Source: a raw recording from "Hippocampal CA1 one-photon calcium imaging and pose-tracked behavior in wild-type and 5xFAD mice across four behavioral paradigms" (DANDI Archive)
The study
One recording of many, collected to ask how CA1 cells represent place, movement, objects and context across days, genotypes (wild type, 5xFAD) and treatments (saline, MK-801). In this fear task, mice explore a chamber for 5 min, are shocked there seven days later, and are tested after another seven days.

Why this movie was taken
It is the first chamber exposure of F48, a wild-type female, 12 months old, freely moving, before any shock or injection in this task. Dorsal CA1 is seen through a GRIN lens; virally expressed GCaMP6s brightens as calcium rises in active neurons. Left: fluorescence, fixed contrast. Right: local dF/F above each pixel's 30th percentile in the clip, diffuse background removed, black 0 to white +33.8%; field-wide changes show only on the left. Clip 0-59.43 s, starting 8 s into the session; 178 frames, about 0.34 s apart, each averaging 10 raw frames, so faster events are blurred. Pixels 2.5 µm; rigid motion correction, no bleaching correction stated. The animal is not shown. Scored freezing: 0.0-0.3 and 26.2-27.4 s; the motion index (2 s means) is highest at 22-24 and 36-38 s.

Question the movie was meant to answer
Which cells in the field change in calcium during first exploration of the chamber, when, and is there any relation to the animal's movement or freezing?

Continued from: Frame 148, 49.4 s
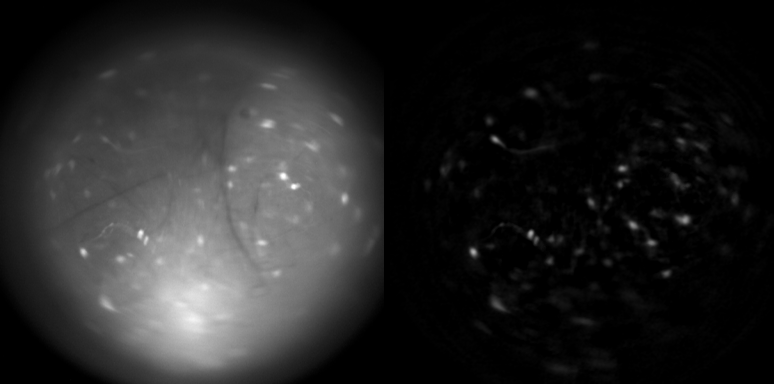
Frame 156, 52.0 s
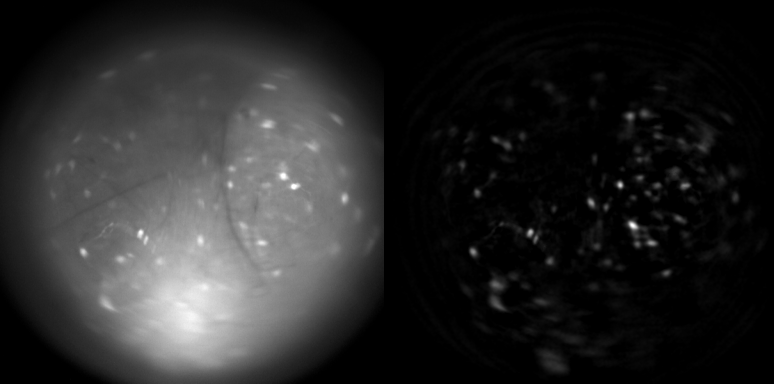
CA1 activity first drops across the field, then returns as a broad recruitment on both sides of the long vessel. The long curved process and its two nearby cells fade by 50.4 s, a response of about two seconds, as expected when bursting stops and dendritic calcium clears. Most other signals are also weak at 50.7 s, though a neuron beside the vessel stays active.

By 51.7 s many small cells beyond the vessel light up together and another neuron close to it strengthens; at 52.0 s more cells join near the vessel's far end. Shared excitatory input probably drives this group again, as at 21.5-22.2 s and 29.2 s, but now about as many sites are active across the vessel as beyond it, including the branched neuron and its arc. Diffuse fluorescence rises with them, by about 15% across the whole field between 50.7 and 52.0 s.

Such a field-wide change fits a shift in network input or blood volume, though a small tissue or focus shift may inflate the count of faint spots. This recruitment occurs outside scored freezing and the highest motion bins, so movement is not needed for it.

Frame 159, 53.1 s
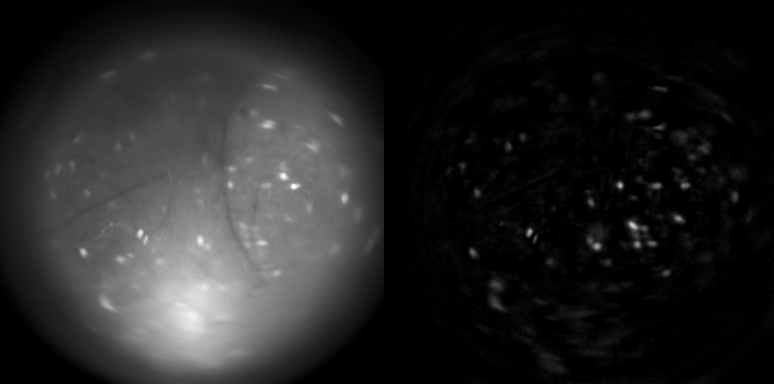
The broad CA1 recruitment now narrows to a few persistent cells beyond the long vessel, while a neuron across the vessel fires again. Between 52.0 and 52.4 s, a cell switches on beside the brighter neuron lying between the dominant cell and the vessel, the same cell that fired briefly near 2.4 s, and it now stays up through 53.1 s. A diffuse fan of signal, already faint at 52.0 s, extends from it. This is probably a burst with calcium in its out-of-focus dendrites or in surrounding neuropil.

Beyond the vessel, many of the small scattered cells fade by 52.7-53.1 s, as expected after brief firing. The compact cluster beside the vessel stays active, and an elongated cell farther in strengthens, so the shared response does not end uniformly.

The arc-shaped process near the dominant cell largely loses its dF/F by 53.1 s, fitting calcium clearance. However, a blood vessel's outline, which carries no GCaMP, appears in dF/F then, so slight tissue motion may contribute. No freezing is scored.

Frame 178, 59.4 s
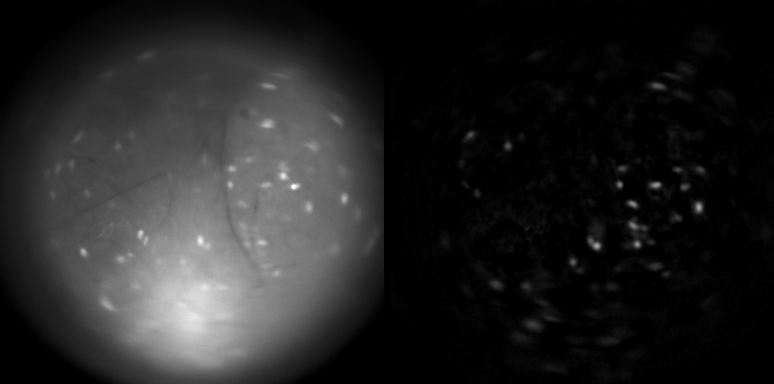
The CA1 group beyond the long vessel quiets to a few cells, then fires again with different leading cells. Its compact cluster peaks near 54.1 s and is almost gone by 56.4 s, as expected when bursts end and calcium clears; a short burst deeper in the group at 55.4 s and one persistent cell beside the vessel interrupt the lull. Diffuse fluorescence barely changes meanwhile, again separating it from the in-focus cells. The pair of cells beside the arc-shaped process also loses its dF/F.

By 57.4 s a neuron near the opposite edge lights up with a thin curved process, probably a dendrite filled by a burst; the process fades before its soma. It lies close to the process seen at 22.8 and 48.7 s but has a different pattern, so it is probably another neuron. The pair between the dominant cell and the vessel reactivates with its diffuse fan, supporting a repeated response. Near 58.1 s a neuron just beyond the vessel fires strongly, the same one that led at 24.8 and 29.5 s, then dims as a cell deeper in strengthens by 59.4 s.

No freezing or motion peak is scored here. Across the clip, local groups recur with changing members; movement may contribute, but one freezing bout after the start cannot establish a link.

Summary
CA1 neurons fire sparsely, and each burst admits calcium that GCaMP6s reports with a decay of a second or more. Here, activity passed among small groups while most cells stayed near baseline. A few neurons stayed bright far longer than one burst's decay would explain: the dominant cell, which was already fading from about 8.5 s and had lost half its signal by 19 s; the far-margin cell, from 10.7 s, fading after about 38 s; and the branched cell, from about 24 s, fading after about 39 s and briefly reactivated at 49.4 s. Others responded briefly, several more than once, including a curved process at 22.8, 26.5 and 48.7 s.

The population beyond the long vessel was recruited most broadly near 5.7, 22.2-23.2, 24.8-25.5, 37.6 and 52.0 s, and less so near 29.2 and 58.4 s, with changing members, probably from shared excitatory input. Diffuse fluorescence also rose and fell by 10-15% across the field. The marginal glow had one large rise of its own at 8-12 s, probably from out-of-focus neuropil or cells. Slight motion or focus change probably inflated some faint spots.

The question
The movie answers this partly. Which cells change, and when, is fairly clear for strong responders: the dominant neuron (0.0 s), the far-margin neuron and the cell with a labelled process (15.1 s), the group beyond the vessel (23.2, 40.3, 59.4 s) and the branched neuron (40.3 s). Weak spots are less certain.

In this clip activity does follow movement loosely. Mean dF/F beyond the vessel correlates with the 2 s motion index (r = 0.68; no circular time shift does as well), field-wide fluorescence less so (r = 0.54) and the marginal glow not at all. Four of the five broad recruitments fall in high-motion bins; 52.0 s does not. This is not general: over all sites the correlation is 0.55 here, but −0.13 and −0.73 in two other wild-type mice on first exposure, filmed later in their sessions. At the 26.2 s freezing onset diffuse fluorescence fell by about 14% within a second, the steepest fall of the clip, while a few cells brightened. It is one bout, and two bouts in another wild type show almost no change. Position is unavailable, so place coding cannot be judged.

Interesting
1. Processes lie in the imaging plane (15.1, 23.2, 40.3 s). Imaging from above CA1 usually reaches basal dendrites and transverse offshoots of apical ones [PMC9249394]. These could be basal dendrites, interneuron dendrites or tilted tissue. The processes are clear, their identity uncertain. Test: cell-type-specific labelling and two-photon stacks or histology.

2. Some neurons kept high calcium for 15 s or more. Long responses also occur in the other mice's clips. This could mean sustained firing tied to place or state, an interneuron, or abnormal calcium handling from indicator expression or age; viral GCaMP can cause aberrant hippocampal calcium waves [PMC11265795], though no slowly travelling wave is evident here. Duration is well supported, cause is not. Test: position tracking, repeat sessions, electrophysiology, and nuclear GCaMP checks.

3. The group beyond the vessel looks like a co-active cluster but is not clearly one. Pairwise correlation is about 0.13 below 40 µm, where optical overlap is likely, 0.06 at 40-80 µm and 0.03 or less beyond 150 µm, and no higher within the group than elsewhere. That agrees with two-photon work finding no local clustering of CA1 place cells [PMC12933062]. Test: neuropil-corrected correlations over the full session.

